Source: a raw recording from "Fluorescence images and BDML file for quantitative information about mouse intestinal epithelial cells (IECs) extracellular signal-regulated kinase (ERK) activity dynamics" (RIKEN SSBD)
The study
ERK activity was imaged in mouse small-intestinal epithelium, in a living mouse and in organoids, with the nuclear FRET sensor EKAREV-NLS, whose FRET/CFP ratio rises when ERK phosphorylates it. Organoids were filmed before and after TPA, EGF or kinase inhibitors; only part of the study is available.

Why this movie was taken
It is one recording of that series, testing an EGFR inhibitor after Wnt activation. A small-intestinal organoid in Matrigel had 24 h in EGF/Noggin/R-spondin medium with 5 µM CHIR99021 (Wnt activator). Two runs of one field are joined: frames 1-5 (0-4 min) are baseline; 1 µM PD153035 (EGFR inhibitor) was added around the 88 s gap before frame 6 (5.5 min; timing inferred). 35 frames, otherwise 60 s apart, to 34.5 min; two-photon, 840 nm. Left, grey: sensor brightness (CFP+FRET), showing nuclei. Right: FRET/CFP ratio, blue (0.81) through cyan, green and yellow to red (1.54), dimmed by brightness. Top: maximum projection of 16 planes 4 µm apart (ratio from the brightest plane); bottom: plane 6 alone. 0.497 µm/pixel. Drift is uncorrected; bright dashes in frame 6 are a likely scan artefact; channel order is inferred; colour outside nuclei does not report ERK.

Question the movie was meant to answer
Does ERK activity in the cells of a CHIR99021-treated organoid vary between cells or over time, and does it change after EGFR inhibitor is added?

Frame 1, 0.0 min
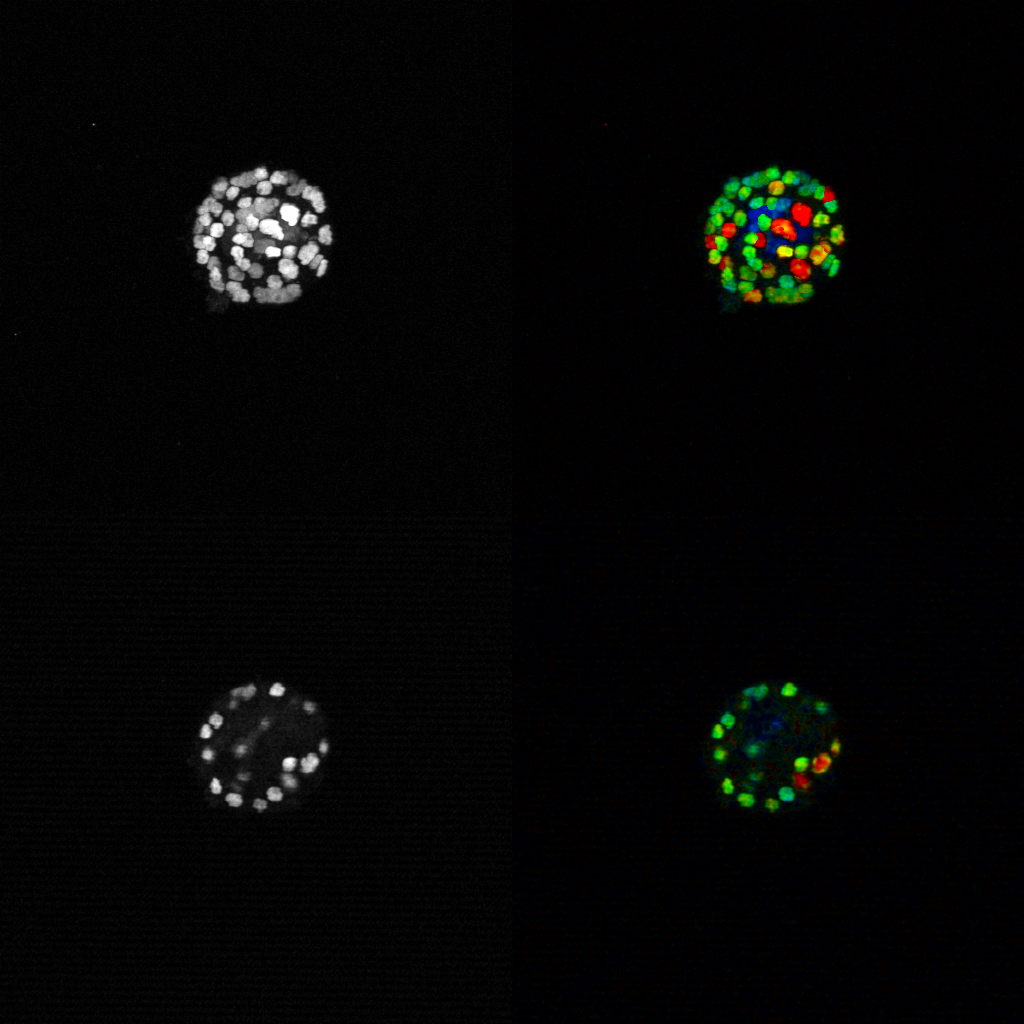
The organoid is a closed epithelial cyst of mouse small-intestinal cells. In the single plane, nuclei form one layer around a mostly dark interior, the lumen, and no crypt bud is obvious. In such organoids, the apical surfaces normally face the lumen and the basal surfaces face the Matrigel. CHIR99021 blocks GSK3, so β-catenin accumulates and Wnt target genes stay on, which generally favours stem and progenitor states at the expense of absorptive differentiation. EGF in the medium, and ligands the cells make themselves, can activate EGFR, which drives ERK through Ras, Raf and MEK. PD153035 will block EGFR's kinase, testing how much ERK activity depends on that receptor in Wnt-activated cells.

Before inhibitor, ERK activity is already uneven. Most nuclei have an intermediate FRET/CFP ratio, while a scattered minority sit near the top of the scale, often beside much lower neighbours; in the single plane, high cells cluster on one side of the wall. Shared medium therefore does not set a uniform ERK level; cells probably differ in receptor signalling, feedback or identity. One time point cannot separate brief pulses from stable differences. The dim, low-ratio material inside is probably shed cells or luminal contents, and should not be read as low ERK.

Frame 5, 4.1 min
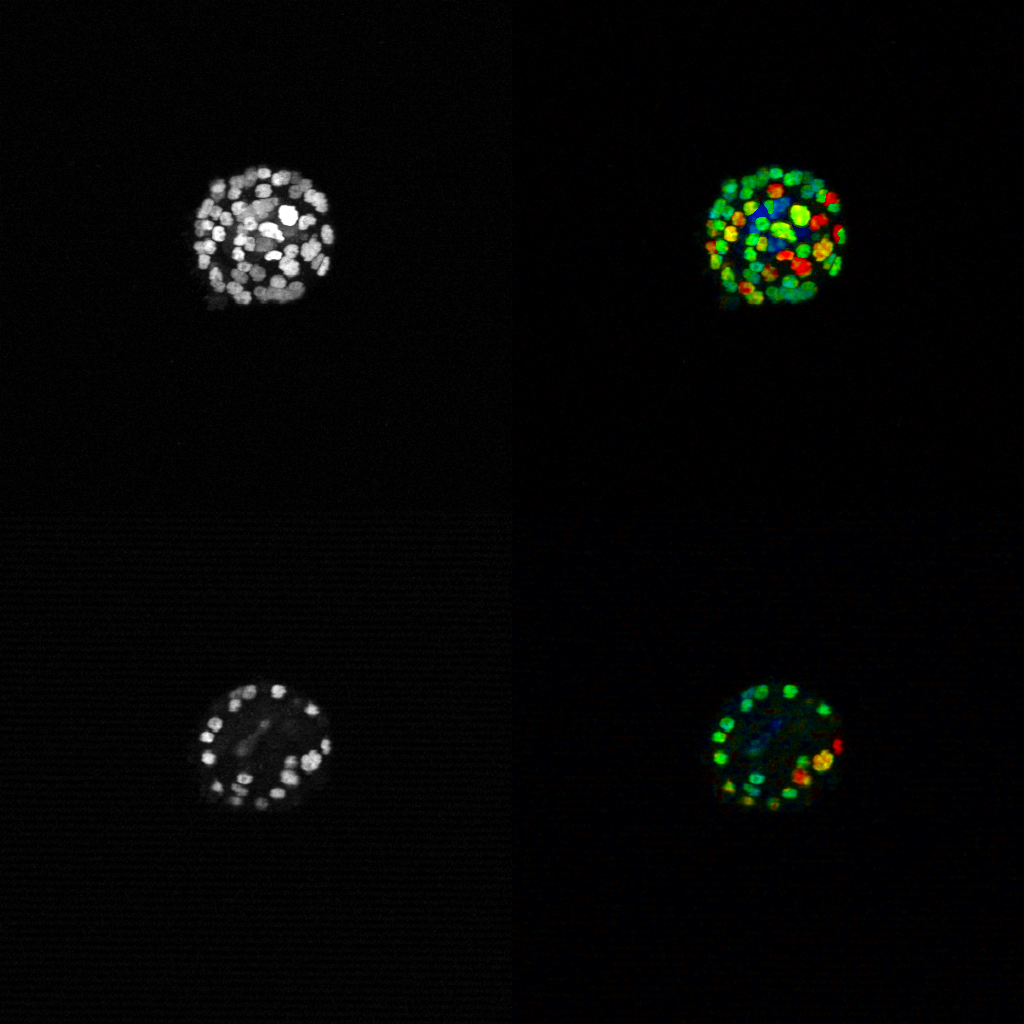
Individual cells are switching ERK up and down within minutes while the organoid as a whole keeps its mixed state, so at least part of the earlier unevenness comes from asynchronous pulses. Rises and falls are balanced: about six of 37 followed nuclei climb clearly and six drop, so the high minority stays roughly constant. Two large, bright neighbouring nuclei near the centre of the projection fall stepwise from the top of the scale to an intermediate ratio. Their outlines hardly change, which makes loss of focus an unlikely cause; their sensor brightness is at the display ceiling and cannot test this. Meanwhile a nearby cell toward the organoid's edge climbs from intermediate to high, as does an edge cell in the single plane. A few high cells stay high throughout, so longer pulses or stable differences remain possible.

The falls probably reflect feedback on Ras–Raf–MEK and phosphatases reversing ERK and sensor phosphorylation; the rises may follow local EGFR ligand release, as in other epithelia [PMC8548211]. Because cells turn ERK down without inhibitor, a drug effect must appear as a population-wide fall or loss of new pulses.

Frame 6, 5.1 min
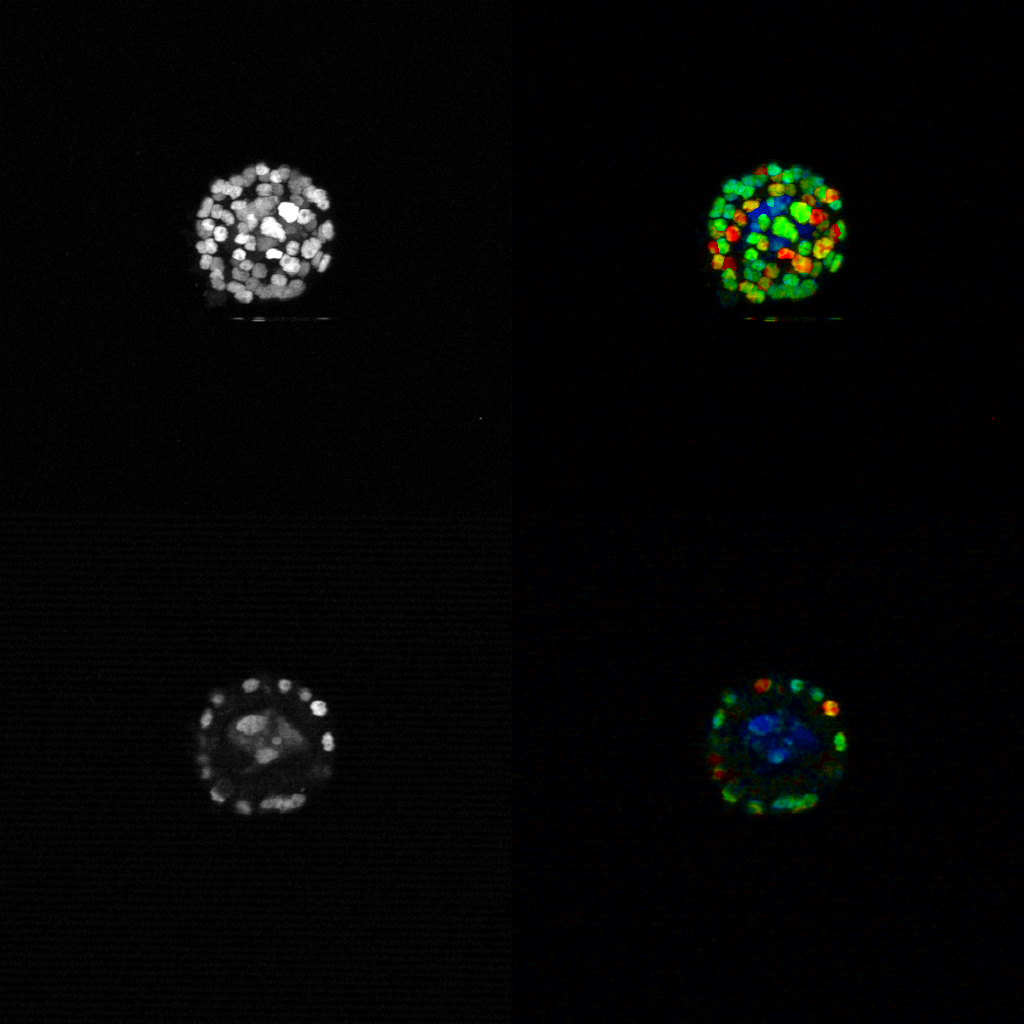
The epithelium still holds its mixed ERK state in the first frame after the presumed PD153035 addition, with no population-wide fall. In the projection, many nuclei stay intermediate and a scattered minority remain high. A cell toward one side of the organoid climbs from moderately high to near the top of the scale, while several previously high cells ease slightly and the two large central nuclei remain down. This mixture resembles the baseline pulsing. The drug has had at most about 90 s to cross the Matrigel, reach the basal receptors and block them; ERK and the sensor must then be dephosphorylated, so a lag is expected.

The single plane now cuts a different level of the organoid, so its newly seen high cells cannot be read as fresh activation. This level shows rounded, low-ratio bodies separated from the epithelial wall by a dark gap, strengthening the view that they are luminal contents, probably shed cells.

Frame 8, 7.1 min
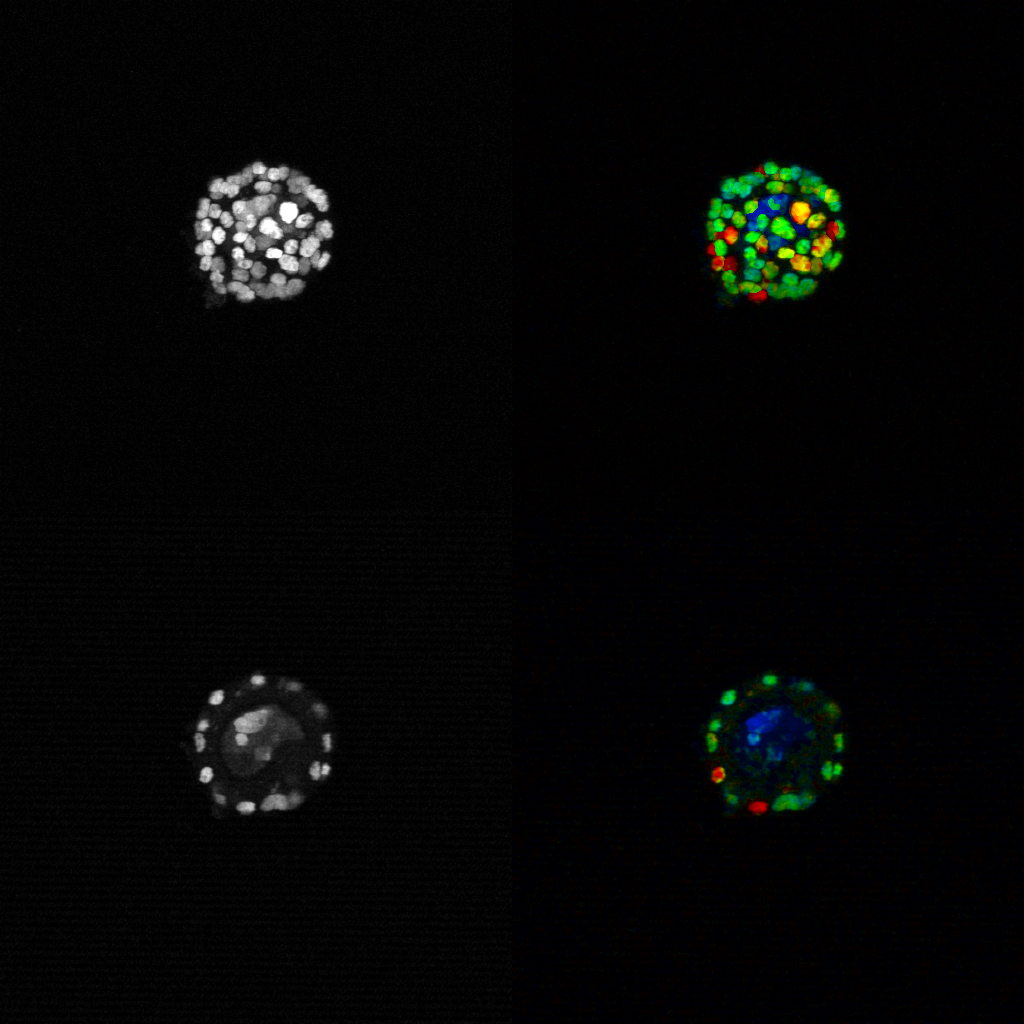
Individual cells are still switching ERK on and off, so any EGFR block is not yet strong or uniform enough to silence the epithelium. One of the two large central nuclei that fell during baseline stays intermediate for another minute, then climbs to a high ratio, while its partner stays intermediate. Its outline and place hold steady as it climbs, so it is very probably the same cell firing again within minutes, which favours repeated pulses over a fixed state. A cell at the organoid's edge rises over two successive frames to the top of the scale.

Meanwhile, several high cells elsewhere in the projection drop toward intermediate, but a cluster on the opposite side stays high. The falls could be early inhibition or ordinary pulse endings. The new rises suggest incomplete EGFR block, delayed drug arrival, or input from another receptor. The single plane's level is still shifting, so cells that change there are not reliable evidence on their own.

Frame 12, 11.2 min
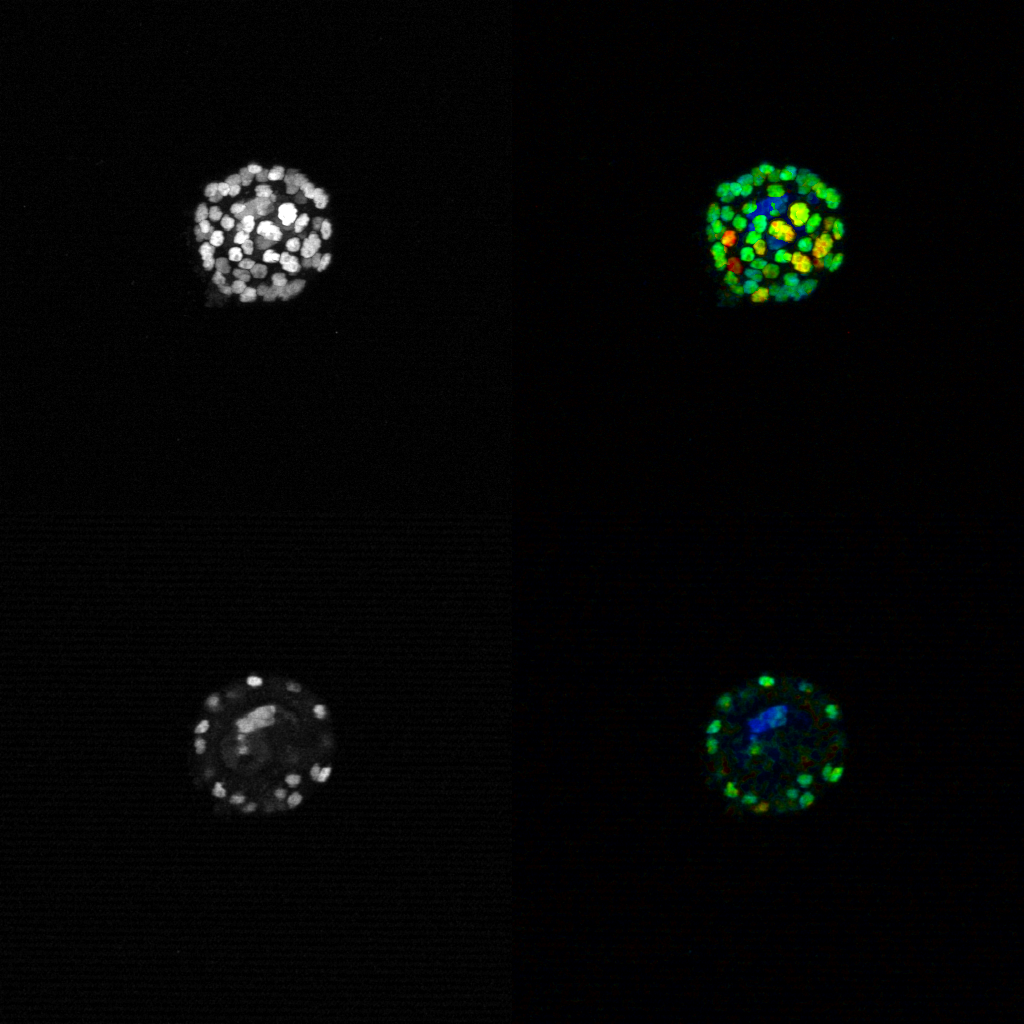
The highest ERK activity is now draining from the epithelium, the first change broad enough to suggest that PD153035 is acting. Until about 9 min many high cells hold, and a small central cell even rises, but over the next two minutes that cell, the upper large central nucleus and high cells on several sides of the organoid step down together. By 11 min only two cells on one side remain near the top of the scale. The falls take minutes, as expected if phosphatases erase ERK and sensor phosphorylation once EGFR stops feeding Ras–Raf–MEK.

New activation has not stopped entirely: the partner large nucleus climbs from intermediate to moderately high by 9 min and stays there, perhaps through incomplete block or another receptor. Most cells keep their intermediate ratio, so the high peaks are being lost before the common level. That level may be EGFR-independent, slower to decay, or partly sensor background. Coincident pulse endings remain possible; sustained absence of new pulses would argue against them.

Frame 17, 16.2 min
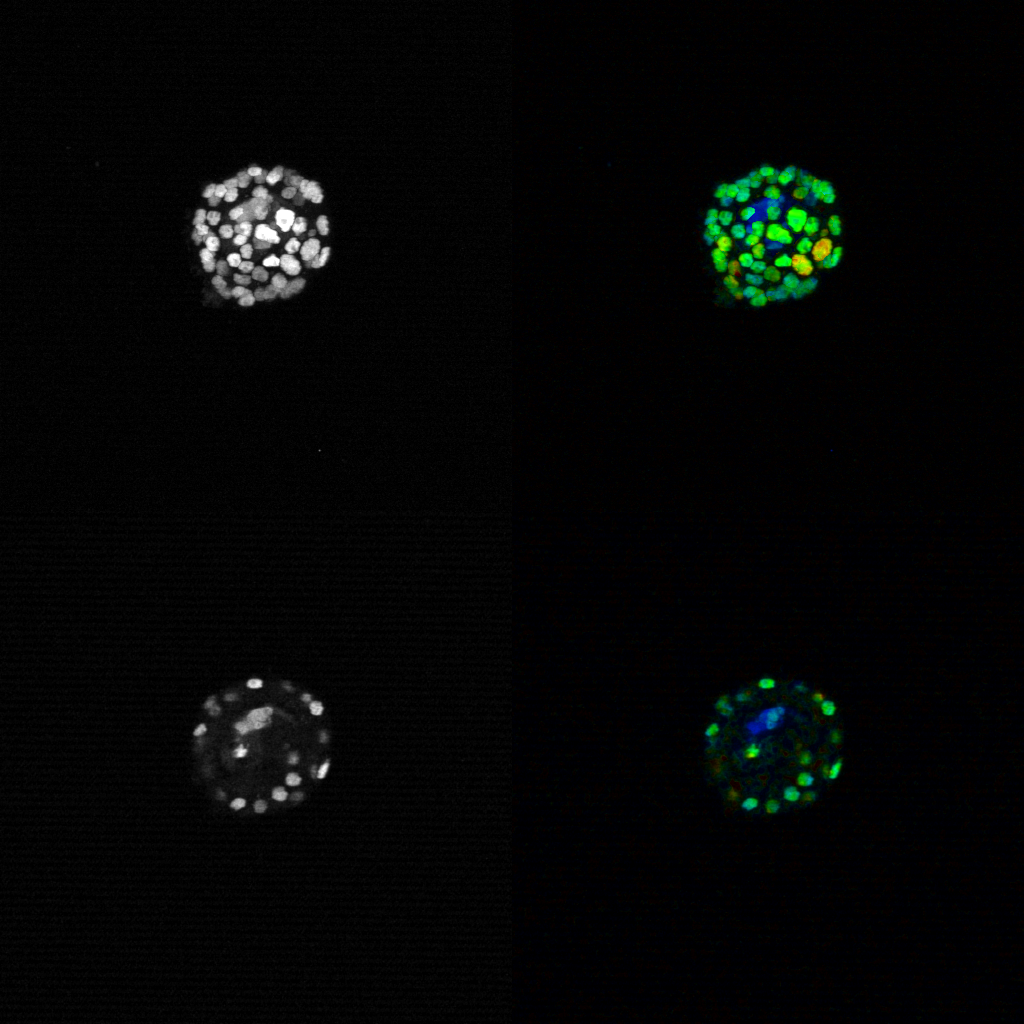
The high-ERK state keeps collapsing across the epithelium, and the ratio is becoming more uniform, which strengthens the case for an EGFR block. Both large central nuclei settle to an intermediate ratio over the first few minutes. The brighter of the two holdouts declines steadily until about 14 min; the dimmer one stays near the top until 13 min, then drops to moderately high. Few cells replace them, unlike the baseline's turnover of pulses, so EGFR probably supplies much of the drive for the peaks. The common level persists but has slipped slightly: the median nucleus is near 1.13, against 1.20 before inhibitor, as upper-intermediate cells sink toward the lowest ones, which hardly move.

One pair of neighbours on the opposite side breaks the pattern. Both were already high before inhibitor, the inner one at the top of the scale, from which it has since fallen. Here both dip to about 1.3, then recover slightly by 15–16 min and remain well above their surroundings. They may partly escape the block or use another receptor. Alternatively, they may be nearing mitosis: CDK1 can also phosphorylate EKAR-type sensors in G2/M, without ERK [PMC12616953].

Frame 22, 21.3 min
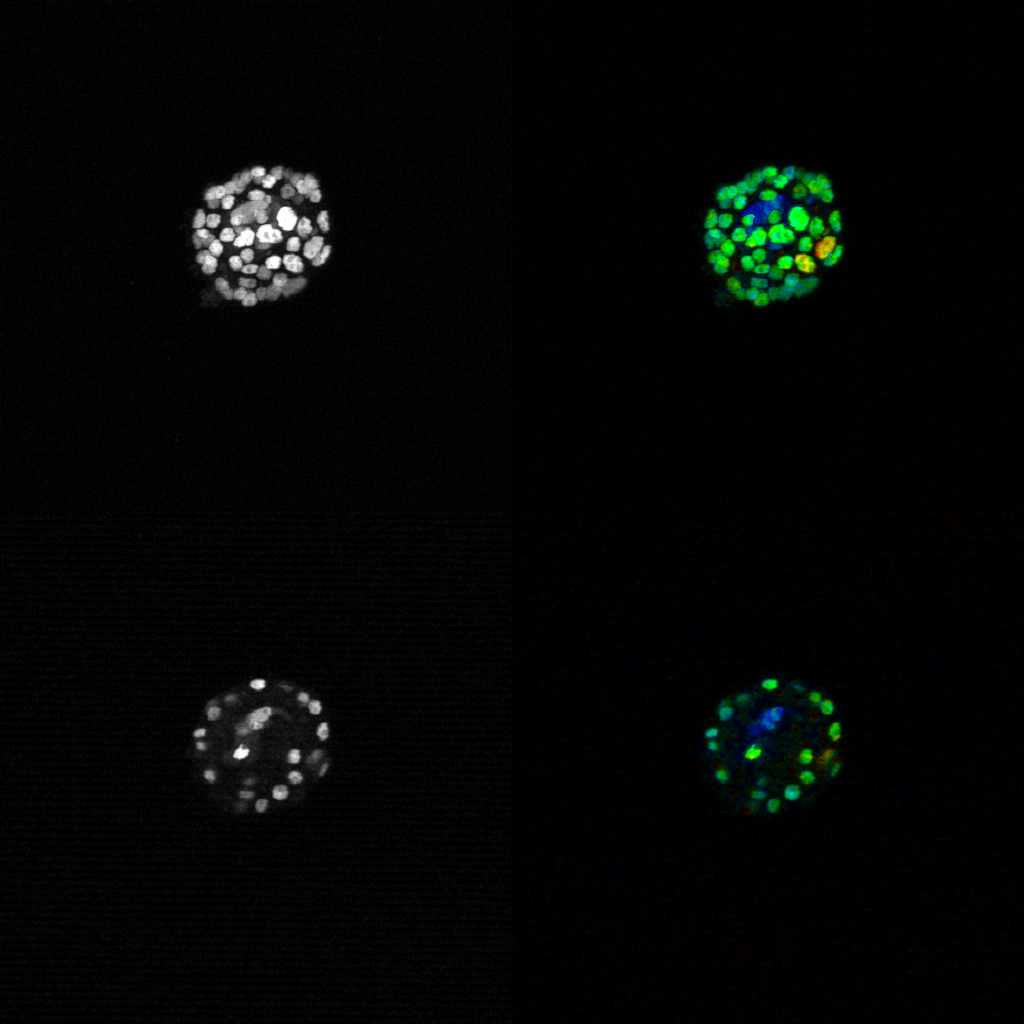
The epithelium has settled into a quieter, more uniform ERK state, and it stays there for another five minutes. The dim holdout on one side fades from view: its sensor signal drops toward background while its ratio is still moderately high, so it probably leaves the imaged depth and its ERK activity cannot be said to have ended. No bright nucleus clearly starts a new pulse, whereas at baseline cells switched up within a few minutes. This sustained absence is what EGFR block predicts and makes a chance coincidence of pulse endings less likely, though there is no vehicle control here. Most nuclei hold an intermediate ratio rather than falling further, so the remaining signal probably reflects EGFR-independent ERK activity, sensor background, or both.

The neighbouring pair is the lasting exception. Both cells stay clearly above the rest, near 1.3–1.4, with small fluctuations but short of the top of the scale. Their sensor remains confined to intact nuclei, so neither has entered open mitosis, but late G2 or prophase CDK1 activity is not excluded. Persistent input from another receptor, or a lesion downstream of EGFR, would also fit.

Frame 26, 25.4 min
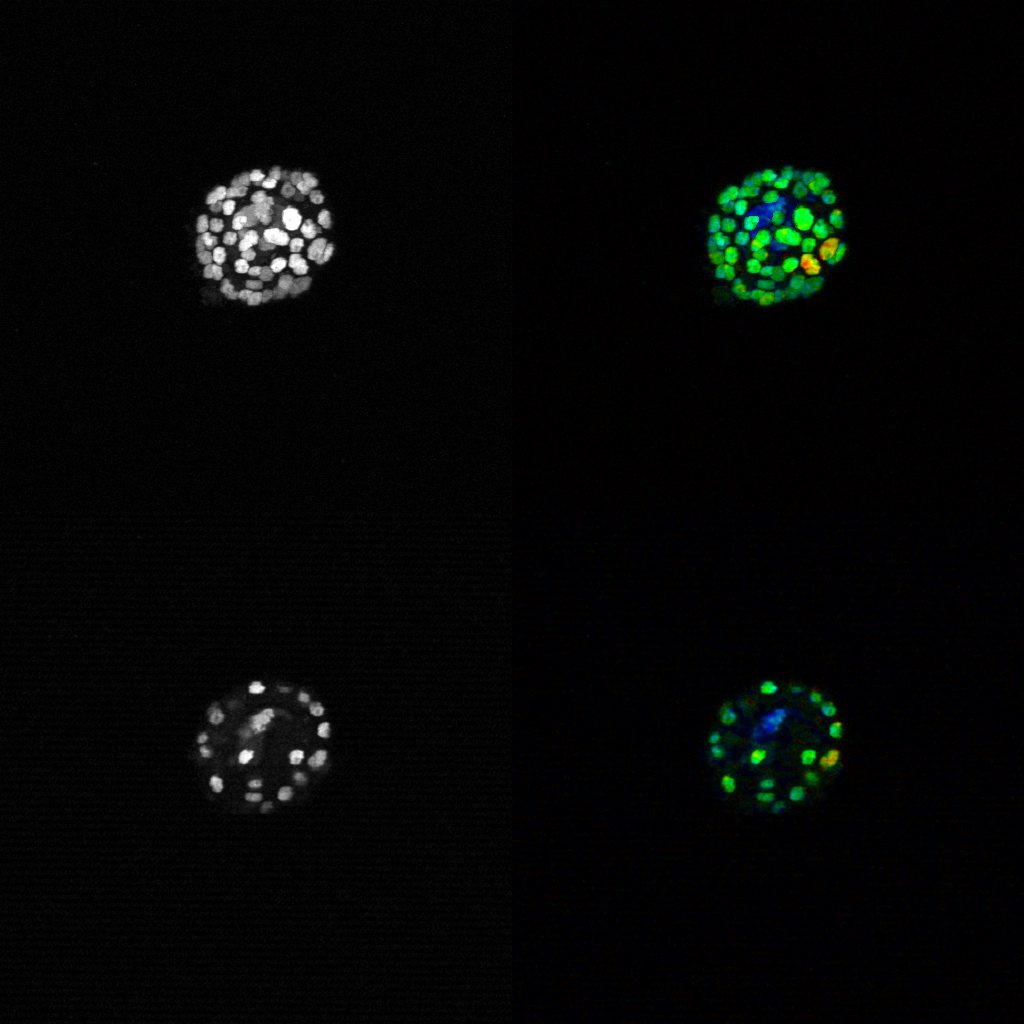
The epithelium stays in its low-pulse state about 20 min after the presumed drug addition: most nuclei keep an intermediate ratio, and no new high cell clearly appears outside the exceptional pair. High cells fell within minutes earlier, so slow decay is now a less likely reason for the common level; EGFR-independent ERK activity or sensor background fits better. In MDCK epithelium, too, deleting EGFR does not lower basal ERK activity [PMC8548211].

The pair persists with only small changes. The inner cell edges up over the last two minutes, from about 1.32 to 1.37, while its outer neighbour holds near 1.35; the change is close to frame-to-frame noise and leaves both below the top of the scale. Their ratios show that the sensor can still report phosphorylation, which argues against a general loss of sensor response as the cause of the quiet elsewhere. Some kinase input therefore persists in these two cells despite the inhibitor. Both nuclei remain intact, with no visible division, so CDK1 before mitosis and EGFR-independent ERK input both remain possible.

